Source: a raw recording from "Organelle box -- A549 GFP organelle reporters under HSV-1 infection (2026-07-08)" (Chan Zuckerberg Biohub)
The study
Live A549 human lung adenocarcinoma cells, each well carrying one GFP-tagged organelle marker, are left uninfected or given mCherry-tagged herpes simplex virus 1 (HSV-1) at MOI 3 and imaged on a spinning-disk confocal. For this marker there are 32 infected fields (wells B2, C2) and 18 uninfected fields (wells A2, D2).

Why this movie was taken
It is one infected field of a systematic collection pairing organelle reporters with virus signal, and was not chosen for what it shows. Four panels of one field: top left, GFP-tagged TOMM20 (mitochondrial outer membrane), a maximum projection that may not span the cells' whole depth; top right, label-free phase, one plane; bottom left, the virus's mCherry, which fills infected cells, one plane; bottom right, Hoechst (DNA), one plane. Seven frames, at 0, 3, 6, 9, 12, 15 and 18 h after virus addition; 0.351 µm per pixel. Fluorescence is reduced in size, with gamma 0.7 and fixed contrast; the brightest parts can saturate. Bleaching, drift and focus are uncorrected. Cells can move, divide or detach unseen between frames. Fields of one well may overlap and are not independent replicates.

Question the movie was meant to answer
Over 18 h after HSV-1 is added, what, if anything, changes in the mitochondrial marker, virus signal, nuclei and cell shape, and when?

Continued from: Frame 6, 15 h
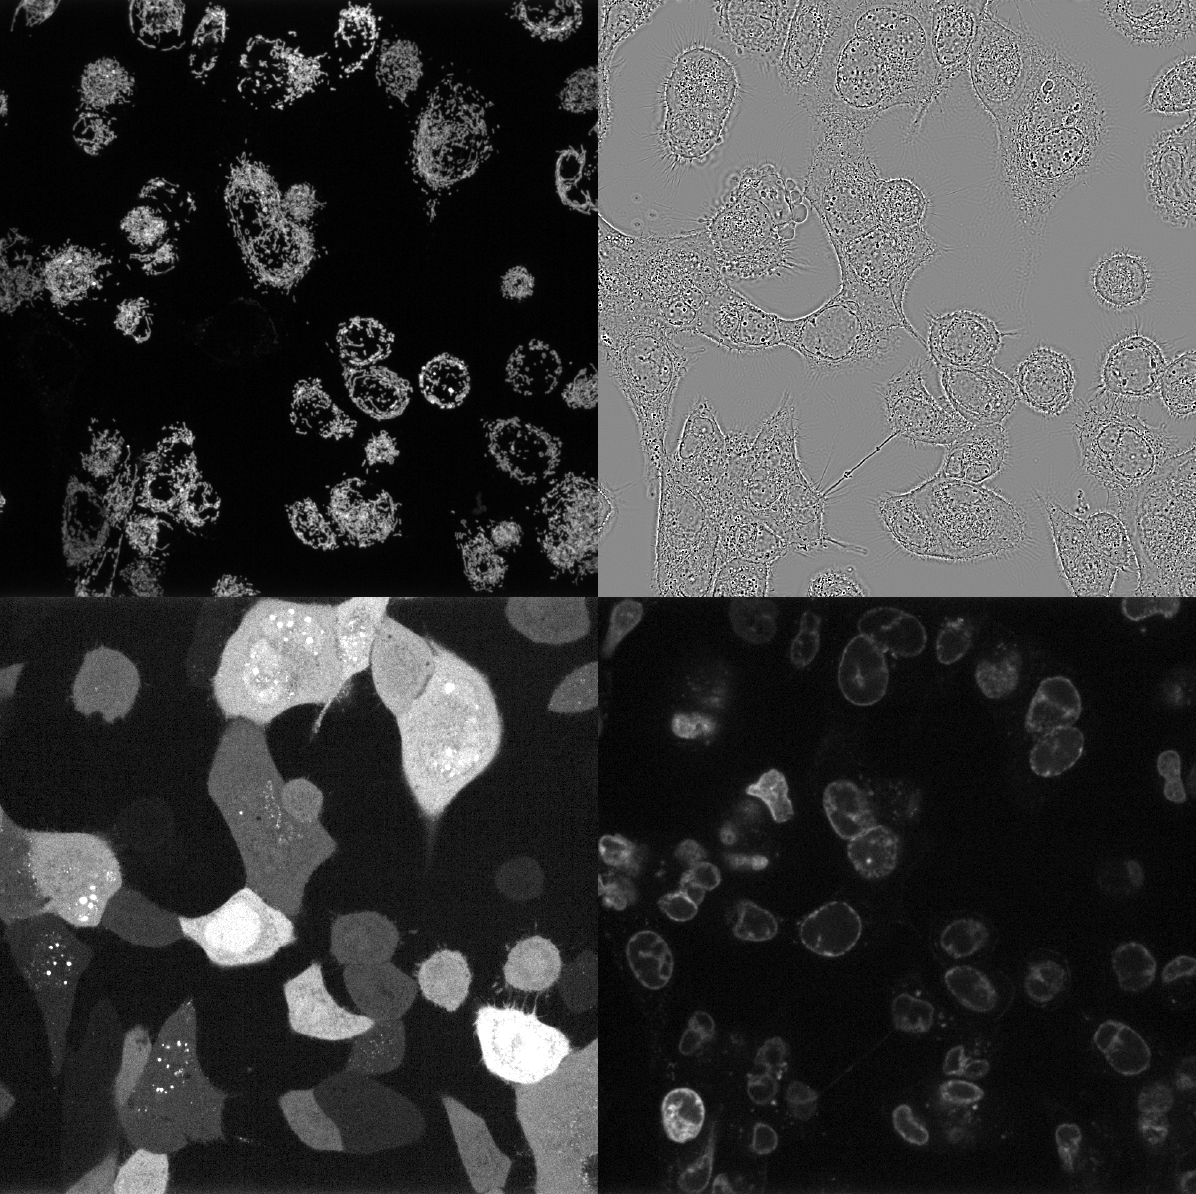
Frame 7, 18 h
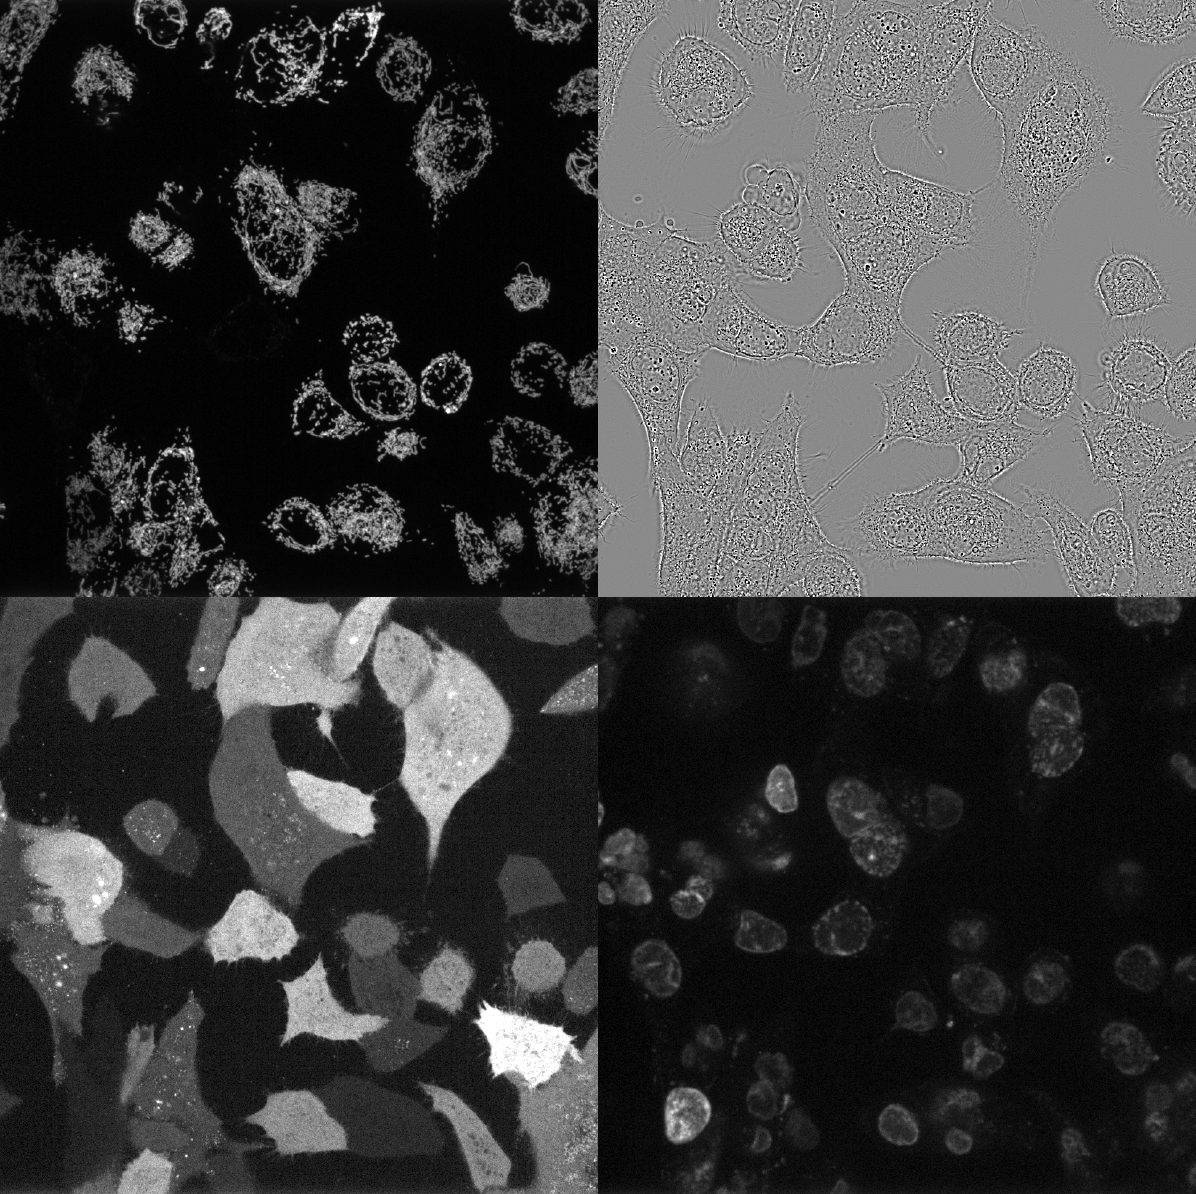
Infection stays productive without destroying the layer: mCherry rises further in some late starters, and most cells remain attached at 18 h. Rounding proves reversible in places. The small central cell that rounded at 12 h has spread against its large neighbour and brightened, and the right-hand cell that had blebbed now has corners again, so compact shape was not always terminal. The formerly slender central cell stays oval.

Mitochondria keep shortening: connected TOMM20 networks now average about 8 µm, roughly half their 9 h length. In the lower central pair, as mCherry rises, long networks have become short rods, suggesting continuing fission. Right-hand cells still hold dots and short rods, so fragmentation is uneven but shows no clear reversal.

The central expresser's nuclear mCherry and many chromatin rims have faded together, and nuclei look speckled; a plane nearer the substrate probably explains this, and another infected field keeps sharp rims at this time, so neither is evidence of recovery. The left blebbed body now holds a compact, bright nucleus, few mitochondria and almost no mCherry, strengthening the case for death, though not for a viral cause.

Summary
HSV-1 turns the nucleus into a viral transcription and replication site, and here its reporter rose cell by cell while the host reorganised unevenly. No mCherry was detectable at 0 or 3 h. It appeared in a few cells by 6 h and about a dozen more by 9 h, then covered about three-quarters of the cell area by 15 h, at very different levels. From 9 h, expressing nuclei developed Hoechst-poor interiors with chromatin rims, widespread by 15 h. This fits replication compartments displacing host chromatin (PMC6832731), though no marker here identifies them. Mitochondria responded in two phases: connected TOMM20 networks lengthened from about 13 µm at 0 h to 17–18 µm at 6–9 h, then broke into rods and dots, averaging 11 µm at 12 h and 8 µm at 18 h, probably because fission outpaced fusion. Threads survived in some cells. Cells retracted from 6 h, mostly between 6 and 9 h, opening gaps and leaving fibres; a few later re-spread. One blebbing cell with little reporter probably died. Most remained attached at 18 h.

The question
The movie answers much of it. Virus signal is clearest: absent at 0 and 3 h, first seen at 6 h, widespread by 15 h and still rising in some cells at 18 h. Chromatin rims appear at 9 h and are clearest at 15 h; their softening at 18 h probably reflects focal plane, since another infected field keeps them sharp. Mitochondria lengthen by 3 h and shorten from 12 h. Cell-free area grows from about 13% at 3 h to 25% at 9 h. Three uninfected fields show no spread of rims and little change in network length, and their gaps close, while two other infected fields repeat this field's pattern. This supports a viral cause at population level, but not for each reporter-dark cell that retracts or blebs. Hoechst dims in uninfected nuclei too, so dimming alone is not a sign of infection. Other work likewise finds elongated mitochondria at 4–12 h and fragmentation later (PMC11045090). Three-hour gaps prevent exact ordering.

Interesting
1. mCherry puncta do not follow overall reporter level: weakly expressing cells carry them at 9 h, and several hold larger spots at 15 h. They could be acid-resistant mCherry in lysosomes, or aggregates. The pattern is fairly certain, its cause is not. A LAMP1 marker, with and without bafilomycin, would test it.

2. One strongly stained lower-left nucleus keeps chromatin throughout to 12 h, then shows a rim and dark interior at 15 h although its cell's mCherry is barely above background; at 18 h the interior looks partly filled, probably from focus. Chromatin displacement therefore seems not to require strong reporter. Confidence is moderate. Staining for ICP4 and ICP8 would show whether replication compartments form in weak expressers.

3. The early expresser, the upper bright cell and the large central cell each hold two nuclei within one mCherry outline. At the top, neighbours had separate borders at 6 h and share one outline at 9 h; the central cell showed one nucleus in plane at 6 h and two at 9 h. Local cell fusion is therefore plausible, as syncytial HSV-1 strains can cause (PMC1779275), though many neighbours keep sharply different reporter levels. Confidence is low, because nuclei can hide outside the plane and binucleate cells also occur before infection shows; membrane labelling and minute-scale imaging would decide.

